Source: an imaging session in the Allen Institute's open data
# Inhibitory neurons take turns in the visual cortex of a mouse that stopped working

Halfway through an hour of early training, a mouse largely stopped working for water and began to run. It went on running in front of the same motionless stripes, and this exposed two things about the inhibitory neurons of its primary visual cortex.

First, they did not act as one pool. About a tenth of them alternated with the superficial majority, each side taking over for seconds at a time, even while running speed held steady. Second, many of them signalled which stripe pattern was on the screen long after it had appeared, and for one pair of patterns their preference reversed between rest and running. The first effect could be a contest between two interneuron classes. The second may reflect where the eye was pointing.

## The circuit and the experiment

Cortical inhibition is divided among several cell classes. Parvalbumin (PV) cells inhibit the cell bodies of excitatory neurons, and somatostatin (SST) cells inhibit their dendrites. Layer 1 holds further dendrite-targeting cells. Cells containing vasoactive intestinal peptide (VIP) mainly inhibit SST cells, which inhibit them in return. Other work shows that high-contrast drifting gratings drive SST cells and suppress many VIP cells (Millman et al., 2020, eLife). It also shows that running in front of a visual stimulus can raise activity in PV, SST and VIP cells alike (Pakan et al., 2016, eLife).

In this five-month-old male mouse, inhibitory neurons of all classes carried the calcium indicator jGCaMP8s. Two-photon imaging followed 507 of them, about 11 times a second, in a column 400 µm wide. Eight planes spanned depths of 36 to 308 µm, from layer 1 through layer 2/3. Activity below means fluorescence as a percentage above each cell's baseline, and changes in it are given in percentage points. No cell's molecular class is known, so every class name attached to these cells is a guess. No pupil or eye measurements were available.

The task was an early stage of change detection. A static grating stayed on the screen and switched between vertical and horizontal 286 times, typically every 9 seconds. A lick within a second of a switch earned water, and a premature lick postponed the switch. Seventeen switches came with free water and are not scored. Each orientation came in two versions, rotated 180° from each other. I take these to be the same bars in different positions. That reading, and which pair is vertical, rest on the usual convention for this task, because the images themselves were not available.

## The mouse stopped answering but kept noticing

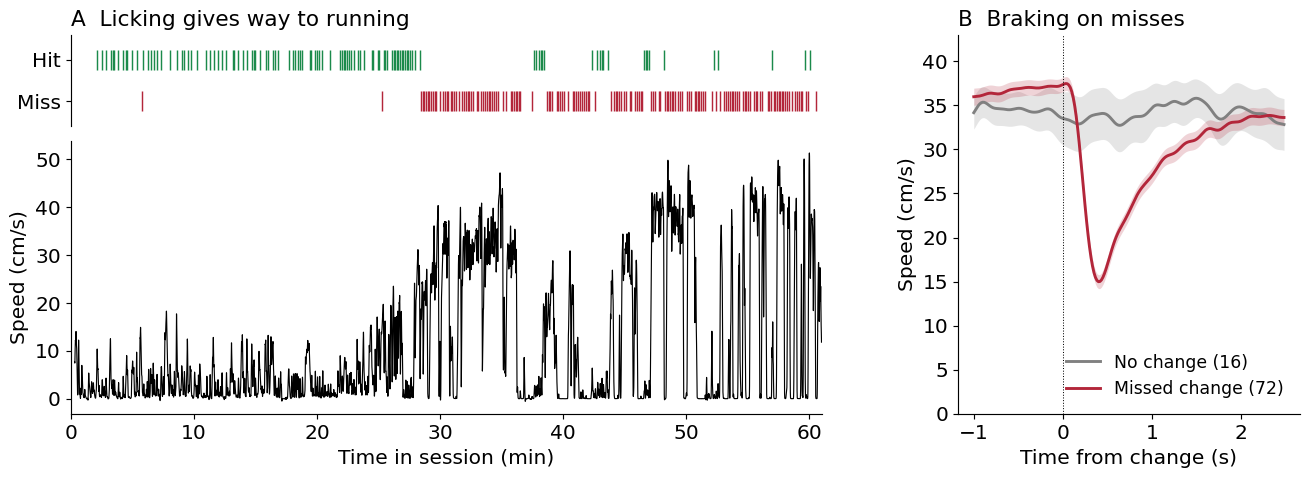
For 28 minutes the mouse licked after 91 of 93 changes, with a median delay of 0.6 s. It was eager and imprecise: it also licked on 8 of 20 sham trials with no change, and it spoiled 292 trials by licking early. Then, having received about 0.9 ml of water, it answered only 22 of the remaining 176 changes, beginning with 49 misses in a row (panel A). The share of time it spent running faster than 10 cm/s rose from 11% to 52%. I call these two periods the first and second halves.

At least during running, the misses were not failures to detect. On all 72 such misses with no lick nearby, the mouse slowed by more than a fifth. Braking began about 0.15 s after the change, and average speed fell from 37 to 15 cm/s by 0.4 s (panel B). Only 1 of 16 sham trials produced such a drop. The braking weakened somewhat with repetition but never disappeared.

The change therefore still reached the motor system after it had stopped producing licks. Partial satiety is the likely reason for the lapse, although the mouse still licked after 10 of the 12 free drops in the second half. The braking could be an innate orienting reflex or the remnant of a learned habit of stopping to drink.

## One cell in ten opposes the superficial majority

Most of the inhibitory cells rose and fell together, and a single shared fluctuation accounted for 28% of their variance. One group of 52 cells stood apart by its pattern of correlations in the first half. The second half independently singled out 46 of the same cells, where chance would give about six. These **opposing cells** occurred at all eight depths, scattered among the others.

The remaining cells formed a continuum without reproducible borders. I divide them by depth into 242 **upper cells**, at 36–152 µm, and 213 **deep cells**, at 192–308 µm.

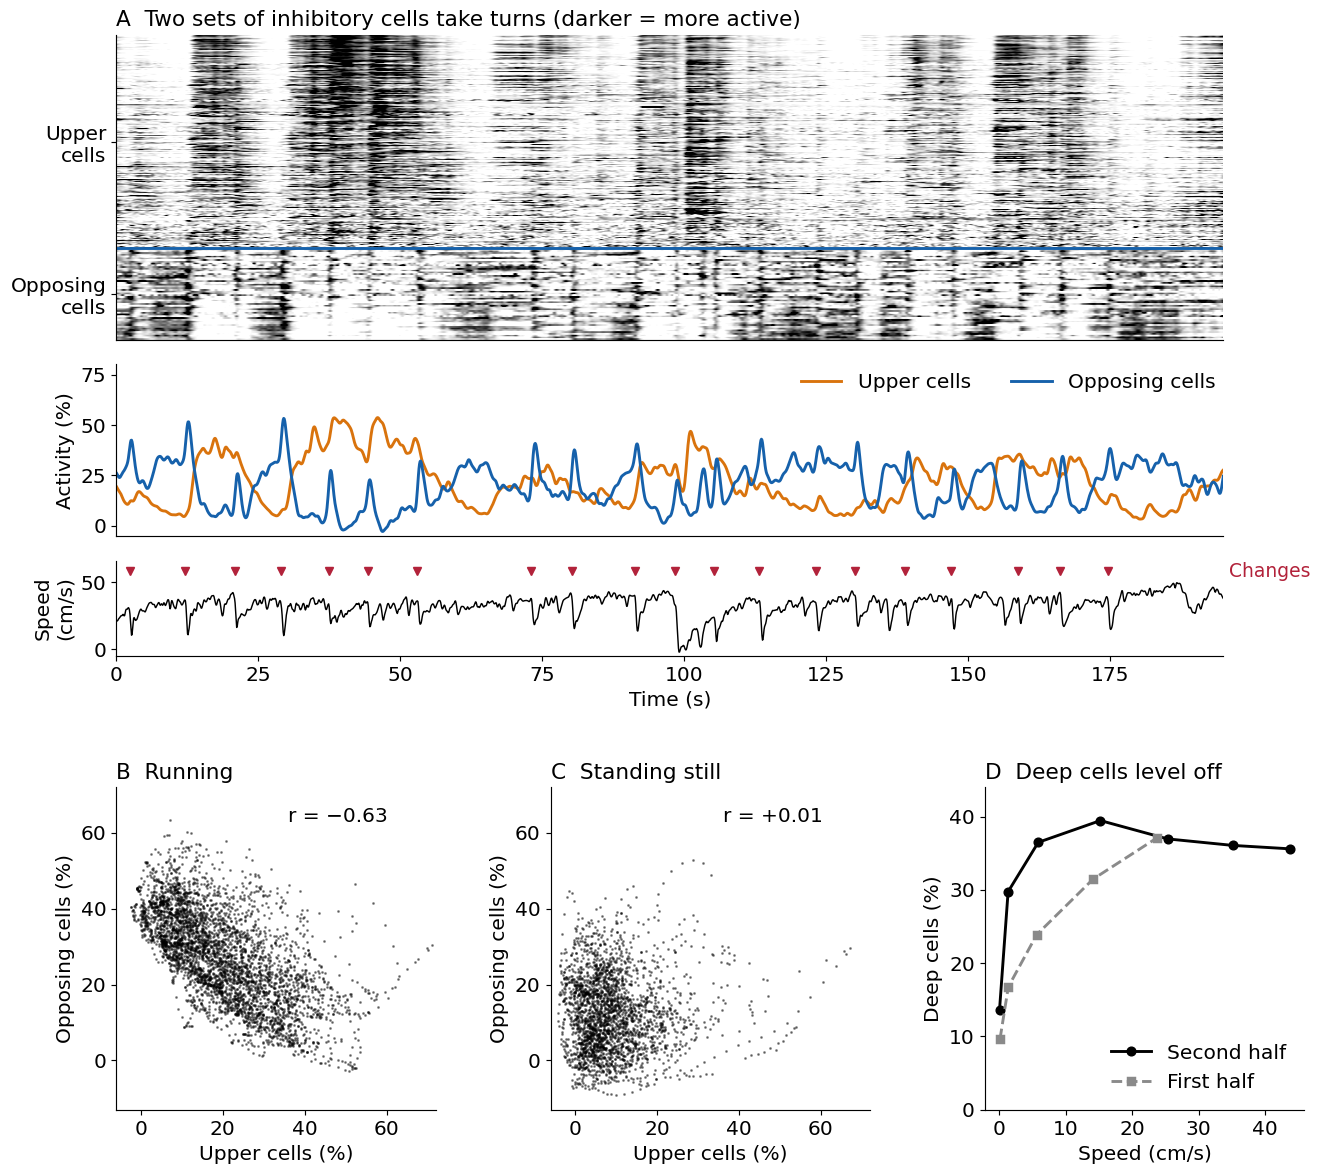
During sustained running in the second half, the upper and opposing cells took turns (panels A and B). Their average activities correlated at −0.63 over 13 minutes of running, and the correlation was negative in every bout longer than 15 s. The swings lasted around 6 s, with no regular rhythm and no measurable lead by either side. The group had a distinct core: 28 opposing cells individually correlated below −0.3 with the upper population, and none of the other 455 cells did.

Speed and the stimulus did not account for the alternation. With speed, grating identity and the average response to a change discounted, the correlation strengthened to about −0.7, whereas time-shifted activity stayed within about ±0.2. Movement of the brain is an unlikely cause, since the opposing cells also stood out by their visual responses when the mouse was motionless.

Two results qualify this picture. The exact strength depends on removing the glow of surrounding axons and dendrites, which rose and fell in unison around both groups. With that glow left in, the correlation during running was only −0.1 to −0.3, although still far below the +0.3 to +0.5 it then showed at rest. Also, the opposition vanished when the mouse stood still (+0.01, panel C). It may have been masked there: discounting the fluctuation shared with deep cells gave −0.41 at rest, although such discounting can itself create a negative correlation.

My guess is that the opposing cells are largely SST cells, and that the upper population is rich in VIP and layer 1 cells. Running would excite both sides enough for their mutual inhibition to decide which one dominates. A shared input with opposite effects on the two groups, such as fluctuating arousal, would look the same.

The ends of the session fit the guess. In the last 18 s, with the screen presumably blank, upper cells reached 58% and opposing cells sat at 1%, both more extreme than in any equally long run during the task. The mouse was running, so the opposing cells may need a visual pattern as well as movement. They were also at baseline before the first grating appeared, although upper cells were unremarkable then. These are only two brief episodes, and the final decline had begun while the grating was still on.

## Deep cells follow movement but level off at modest speeds

In the second half, running raised activity in three quarters of the cells and lowered it in fewer than a tenth. Its hold was strongest in the deep cells, whose average rose from 13% to 36%. The simple distinction between running and standing explained about two-thirds of the variance of that average, against a fifth for upper cells. The effect peaked at 234 µm, where 49 of 51 deep cells were recruited, and weakened again at 308 µm, though optical differences between planes make such comparisons approximate. Running and standing alternated throughout this period, so slow drift in brightness does not explain the effect.

The dependence on speed differed between the halves (panel D above). In the second it was almost a step: deep cells reached 36% at a slow walk of 3–10 cm/s and were no more active above 40 cm/s. In the first it was graded, from 10% at rest to 24% at the same slow walk and 37% at 20–30 cm/s. The indicator may compress high firing rates, but it had not hit a hard ceiling, because a grating change added another 8 points during running.

A signal that levels off, and that differs at the same speed between the two halves, suggests a change of brain state more than a measurement of speed. Many deep cells may be PV cells that follow the overall excitation of the local network. They were not independent of the alternation: during running they followed the upper cells' swings closely (correlation 0.80), at smaller amplitude.

## A change excites the opposing cells most, then tips the balance against them

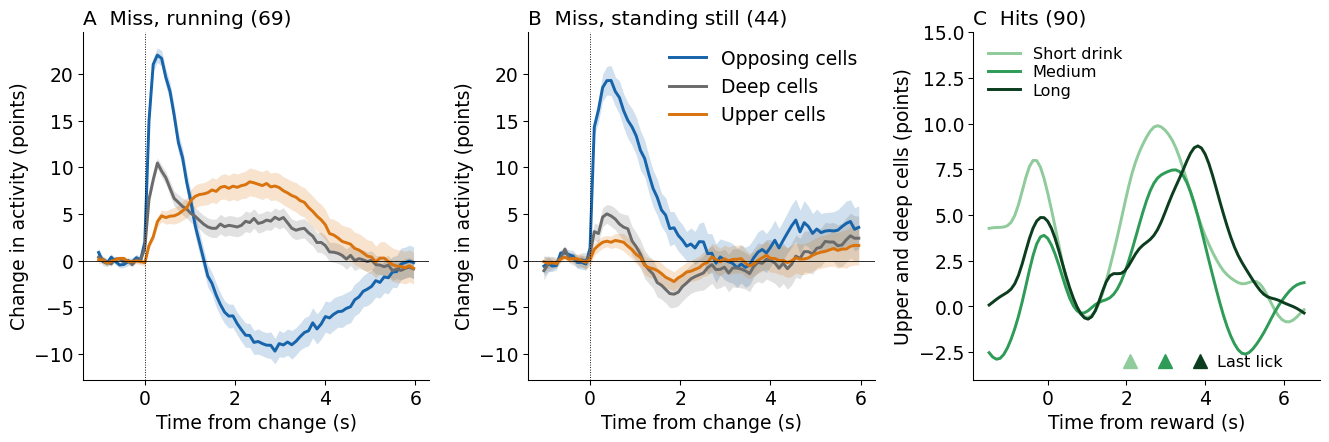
A grating change excited 391 cells (77%) and suppressed 31 within 0.7 s. Almost no cell responded at arbitrarily shifted times. The opposing cells responded most, by 20 points on average, against 7 for deep cells and 4 for upper cells. Opposing and deep cells reached half their peak together, roughly 70 ms before upper cells, a lead of less than one imaging frame.

This first response depended only modestly on what the mouse did about the change. The opposing group responded on 155 of 156 misses. When the mouse was still beforehand, the response was larger on hits than on misses, 26 against 20 points. However, hits also brought movement and started from a lower baseline, so the difference need not reflect attention.

What followed depended on state. Panels A and B show misses, which are free of licking and reward, with shading for standard errors. In the running mouse the roles reversed after about a second (panel A). Between 1.5 and 3.5 s, upper cells stood 7.8 ± 1.4 points above their starting level, and opposing cells stood 7.7 ± 1.2 points below theirs. Individually, 137 upper cells rose and 36 opposing cells fell. Trials with a larger rise on one side had a deeper fall on the other (correlation −0.76). The coupling was as tight at arbitrary moments of running, so the change seems to push the ongoing alternation to one side. The balance recovered after 5 to 6 s.

In the mouse that stayed still, the opposing cells gave nearly the same initial burst, 18 points against 19, but no reversal followed (panel B). Upper cells changed by −0.7 ± 1.1 points. On 18 other misses, when the resting mouse stirred or licked afterwards, both groups rose.

Braking is the obvious rival explanation, because it accompanied every running trial. The size of the upper cells' wave was unrelated to the size of the brake (correlation −0.05). Eight spontaneous slowdowns produced no clear wave, though they are too few to settle the matter. A surge of arousal that both slows the mouse and excites the upper cells also remains possible.

If the class guesses hold, each change during running brings about a second of strong inhibition onto excitatory dendrites, followed by several seconds of release from that source. The early burst probably comes from local excitatory cells responding to the new pattern. As that drive adapts, VIP cells already excited by running could gain the upper hand.

## A second wave arrives as drinking ends

VIP cells across the cortex are known to respond to reward, with slow responses especially common in visual cortex (Szadai et al., 2022, eLife). Here a slow wave also followed reward, but its timing was partly tied to the end of drinking (panel C above).

One second after water arrived, with the mouse licking six times a second, upper and deep cells had fallen back to about their level before the change, a trough that serves as zero in the panel. They then rose by about 7 points and peaked on average 0.4 s after the last lick. The rise occurred on 82 of 90 rewarded trials in the first half and involved 326 of the 455 upper and deep cells. The opposing group, still falling from its visual response, did not rise.

Drinks lasting about 2.1, 3.0 and 3.9 s gave peaks at 2.8, 3.2 and 3.8 s. The peak thus moved a little over half a second for each extra second of drinking, though the link was loose on single trials (correlation 0.38). A fixed delay from reward does not fit, and neither does strict locking to the last lick. Resumed running does not explain the wave, since wheel movement halved as it grew. It may mark the transition out of drinking, with a change of posture or arousal that the wheel cannot register.

## Orientation stays readable for as long as the grating stays

The burst after a change faded within about two seconds, but information about the grating remained. Between 3 and 6.5 s after a change, 175 cells (35%) distinguished the two orientations, 98 favouring horizontal and 77 vertical. Such cells made up 63% of the opposing group, 34% of deep cells and 29% of upper cells. Nearly as many cells did so with the surrounding glow left in.

Most of these biases were small. In only nine cells did the difference between orientations exceed the trial-to-trial standard deviation. Together, however, the cells identified the orientation on all 285 held-out presentations. They still did so on all 34 presentations that lasted long enough to test 20 to 22 s after the change.

Preferences survived the collapse in performance. They correlated at 0.79 between halves, and 102 of the 105 cells with a clear early preference kept its sign. A readout learned in the first half was perfect in the second. The reverse transfer reached only 76%, so the code was not wholly independent of state or time.

The likely source is continuing input from orientation-tuned excitatory neighbours, sampled slightly unevenly by each interneuron. Small eye movements may keep that input from adapting away.

## Running reverses the preference for one pair of gratings

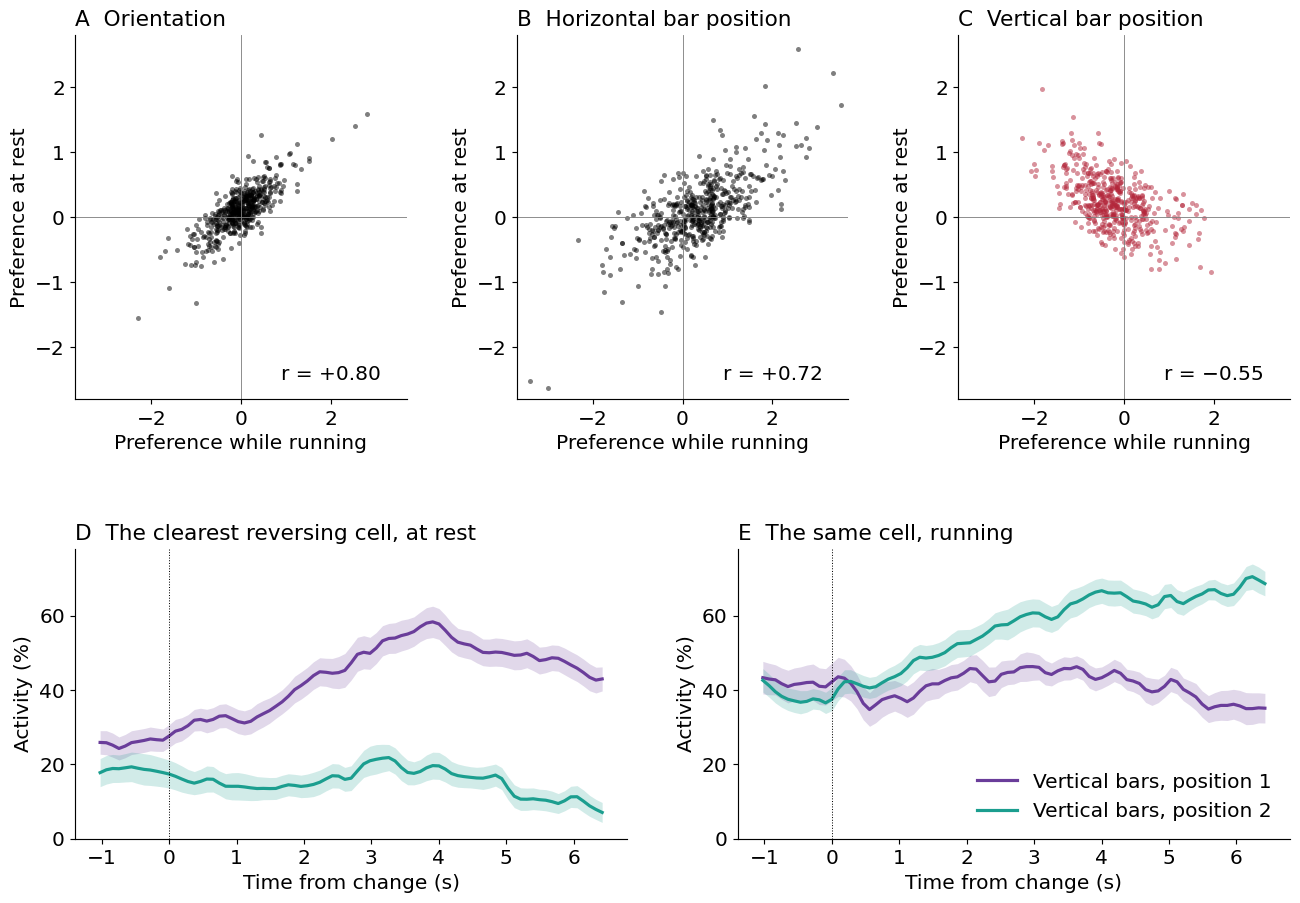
The cells also told apart the two versions of a single orientation. In the same late window, 198 cells (39%) distinguished the two horizontal gratings, more than distinguished horizontal from vertical. Three quarters of them favoured the same version and the surrounding glow differed too, so part of this signal was shared across the patch. For the two vertical gratings, taken over the whole session, not one cell showed a preference.

That absence concealed a cancellation. During running alone, 125 cells distinguished the vertical pair. The population identified the version on 98% of held-out running presentations and 91% of resting ones, with rest here meaning speeds below 5 cm/s. But the two states used opposite codes. A readout learned during running was right only 23% of the time at rest, well below the 50% of guessing.

In panels A to C, each dot is a cell, and preference is its response difference in units of trial-to-trial variability. Preferences agreed between running and rest for orientation (correlation +0.80) and for the horizontal pair (+0.72). For the vertical pair they inverted (−0.55, a size reached about once in a thousand shuffles). Of 98 cells with a horizontal-pair preference in both states, none switched sides. Of 85 cells with a vertical-pair preference in both states, all 85 switched, 77 of them in the same direction, as part of a shift shared by the population. Panels D and E show the clearest case.

The reversal remained with the surrounding glow left in (−0.50). It also remained with the groups' shared fluctuations discounted (−0.57), when cells switched about equally in both directions. It was weaker but still present within the second half alone (−0.37), so slow drift is an unlikely source. A simple increase in response gain during running could not change the sign of a preference.

The most economical explanation lies in the eye. Head-fixed mice move their eyes mainly horizontally (Meyer et al., 2020, Current Biology). Suppose this mouse held its gaze about one bar's width to the side whenever it ran. Light and dark vertical bars would then trade places on the retina, while horizontal bars would slide along their own length and look unchanged. Orientation would be unaffected. This would account for all three results, and because one small patch of cortex views one part of the screen, it could also explain why most cells switched in the same direction.

Without eye tracking this remains a guess. If it is right, the cells never changed their tuning, and part of what looks like modulation by running is a change in the retinal image. Horizontal gaze shifts are unlikely to explain the alternation described earlier, which was at least as strong with horizontal bars (−0.67) as with vertical ones (−0.56).

## What this session adds

In this one mouse, inhibition carried several signals at once: a saturating report of movement, a slow alternation between two intermingled groups, and a lasting description of a static image. Identifying cell types in the imaged tissue, as has been done elsewhere (Bugeon et al., 2022, Nature), would test whether the opposing cells are SST cells. Eye video would test the gaze explanation. Because motivation, running and elapsed time all changed together, the differences between the two halves cannot be attributed to learning or to engagement alone.

